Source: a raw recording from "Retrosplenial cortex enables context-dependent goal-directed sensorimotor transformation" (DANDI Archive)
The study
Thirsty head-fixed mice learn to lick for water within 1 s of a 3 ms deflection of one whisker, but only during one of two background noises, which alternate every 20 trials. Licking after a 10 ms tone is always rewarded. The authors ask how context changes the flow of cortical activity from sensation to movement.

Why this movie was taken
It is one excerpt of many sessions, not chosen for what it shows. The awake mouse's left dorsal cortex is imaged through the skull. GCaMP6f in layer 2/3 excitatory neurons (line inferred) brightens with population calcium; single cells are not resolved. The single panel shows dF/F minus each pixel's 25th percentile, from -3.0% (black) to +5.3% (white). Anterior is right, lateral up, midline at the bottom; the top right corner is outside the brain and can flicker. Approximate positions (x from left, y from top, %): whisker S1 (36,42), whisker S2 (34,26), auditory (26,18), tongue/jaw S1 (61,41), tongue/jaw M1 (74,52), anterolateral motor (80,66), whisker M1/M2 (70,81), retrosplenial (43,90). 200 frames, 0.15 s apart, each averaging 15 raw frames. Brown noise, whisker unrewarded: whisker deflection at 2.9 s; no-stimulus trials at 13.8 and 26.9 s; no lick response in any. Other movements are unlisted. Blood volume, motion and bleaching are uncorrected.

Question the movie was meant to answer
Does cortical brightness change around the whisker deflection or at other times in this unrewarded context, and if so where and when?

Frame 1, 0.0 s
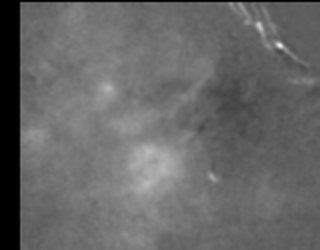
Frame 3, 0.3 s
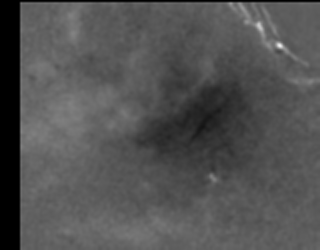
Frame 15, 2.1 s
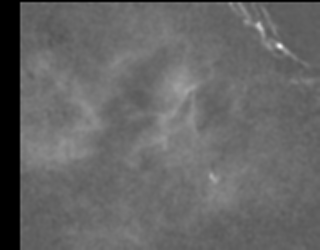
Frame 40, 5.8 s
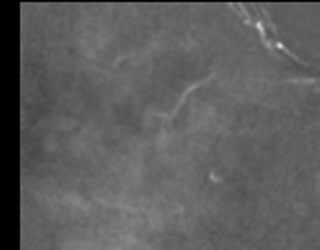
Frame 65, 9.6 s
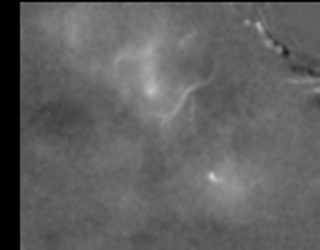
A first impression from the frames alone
Local bursts are followed by darkening in much the same footprint, without the arterial tree darkening. Seen: the medial patch bright at 0.0 s is one of the darkest areas at 0.8 s. The lateral patch bright at 2.5 s becomes a dark patch at 3.3 s that is still present at 4.2 s. Limb cortex bright at 22.1 s is the darkest area at 23.9-24.6 s. In the last two cases the main artery is not dark. The notes treat each dip as a separate lull, but together they suggest a repeated rule: a cortical module fires, then falls below its surroundings about 0.7-2 s later. Known: both post-burst suppression of firing and local capillary or arteriolar blood increase can follow activity. Inference: if neural, each module has a refractory period that would shape where activity goes next and how well touch is received. If vascular, it is a local response distinct from the later territory-wide one. Counterexample: the 26.4 s focus beside whisker S1 has no obvious undershoot at 27.2 s.

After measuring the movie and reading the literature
Some strong cortical bursts leave brief local dimming
Patches of mouse cortex that light up very strongly were darker than the rest of the cortex about a second later in 20 of 31 burst episodes, clearly in two of four mice, and it is untested whether this is quieter neurons or extra blood.

The first reader saw three bright cortical patches turn dark and proposed a rule: a module fires, then falls below its surroundings while the artery stays bright. The decisive test, a simultaneous blood channel, does not exist here, so the cause is untested.

Seen: all three darkenings are in the pixels, and two of three are compact dips where the burst was. The first belongs to a dark wave that began in tongue/jaw cortex before the limb patch had faded. The darkness at 4.2 s is a second, wider dip, and by 24 s the limb patch is dark only against a brighter surround. The artery is not dark in three of three.

As a general rule it fails. Over 51 bursts in this clip, brightness 0.6-2 s after equals brightness before. Troughs follow bursts about as often as they precede them. Counting every focus of at least 1.3%, no GCaMP clip dips significantly below time-shifted controls.

A narrower statement survives. Taking one burst per episode and removing edge and midline foci, 20 of 31 episodes above 2% are followed by a negative value in the same footprint: 3/3 in this clip, 6/9 in the same mouse's other clip, 6/7 in RD039, but 3/6 in RD054 and 2/6 in RD055. The first three also pass an annulus-referenced shift test. The threshold was chosen afterwards, numbers are small, one episode weighs heavily in RD049 b, and this test overturned my earlier view that only RD049 showed it.

Blood is the leading but unproven cause. No correction was applied. RD039's map after limb bursts shows a dark arterial tree, RD049 b and RD055 darken toward the central vascular territory, and GFP darkens broadly about 1.4 s after bright peaks. In RD039 the dip lies in frames with vessel signature and not in the clean ones. Against blood: the main clip shows no dark tree, clean RD049 b foci still dip, and the few local GFP bursts do not dip relative to the brain. Capillary blood would not show a tree (inference).

Subtracting a fixed percentile cannot make a dip in time; subtracting the brain median can, when the rest brightens; the annulus reference partly guards against that.

The source passages read do not report this. PMC11002944 already reports depression in an activated footprint after stimulation, blood-corrected. What would be new, a one-second suppression after spontaneous bursts, is not established.

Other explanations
1. Neural post-burst suppression, about 0.25. For: compact, partly footprint-matched dips in the main clip without arterial darkening; strong bursts only. Against: absent in RD054 and RD055; RD039 dips carry vessel signature; no reference channel or electrode, so cannot be separated from capillary blood.
2. Selection of striking cases from a fluctuating signal, about 0.25 for the dips (and the main reason the general rule fails). For; 26/48 episodes negative. Against: annulus-referenced shift tests in the main clip, RD049 b and RD039, though with a post hoc threshold, four thresholds x two references tried, small n.
3. Blood measurements against the leading account: GFP local bursts do not dip relative to the brain median (n=6, post +0.61, pre +0.33; n=2, post +0.01 but pre +1.53); GFP troughs are rarely preceded by a burst (3%, followed 27%). The 25/25 GFP ROI events with post<pre come from about four brain-wide peaks. GFP therefore shows broad delayed darkening, centrally biased (limb -1.81, brain median -0.61), not a footprint-confined dip; licking also differs in that clip.
4. Motion: edge lines change at 22 s; a secondary contributor at most (inference). Speed does not discriminate: 99.5th percentile frame change 1.26% main, 1.29% GFP.
5. Processing: subtracting each pixel's 25th percentile is a constant offset and cannot create a dip in time, but it can alter which patch looks darkest; I median-referenced each pixel. Global-median subtraction can create apparent local dips when the rest of the brain brightens, as at 23.9-24.6 s; the annulus reference partly guards against this. The 0.15 s averaging can only blur dips; the 30 s excerpt limits n and cuts case 1.

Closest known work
PMC11002944 (opened, passages), nearest: widefield GCaMP6s in mouse visual cortex falls below baseline after microstimulation, most prominently where calcium had risen, after haemodynamic correction. Same: activation then depression in the same footprint. Differs: 10 s stimulation, depression about 5 s after offset for tens of seconds. Left as new: only the about 1 s version after spontaneous bursts, if neural, which is untested here.
PMC12119086 (opened, passages): GFP-only imaging shows rises and falls comparable to activity sensors, attributed to haemodynamic occlusion, spatially heterogeneous. Differs: event-aligned, not local bursts.
PMC5003860 (opened, passages): haemoglobin absorption contaminates widefield GCaMP and how to correct it.
PMC5328594 (opened, passages): spike-triggered mesoscale maps, 20% of cortical neurons associated with triggered inhibition; GFP control. Differs: triggered on single neurons.
PMC4922613 (not opened, search abstract only): local and global haemodynamic components.

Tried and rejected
Tests that could not be run: blood reference channel, session-long burst averages, movement regressors, adequate GFP local bursts. Earlier analysis counted several foci of one burst separately; a check's main-clip n=3 at >2% is only two episodes, and its RD039 result (p 0.075) included edge/midline foci; a check replaces it. A single RD049 b episode at 15.0 s (-1.87) weighs heavily; leaving out the most negative episode leaves -0.08 (global) and -0.12 (annulus). A fixed limb ROI suggested a limb-specific dip (11/13 events post<pre), but it overlaps the centre of the vascular territory that darkens in GFP, so I do not claim limb specificity. The first reader's 26.4 s counterexample is confirmed (post +0.52). No duplicate frames; near-white saturation 0.07%. Phase-randomised surrogates not run.

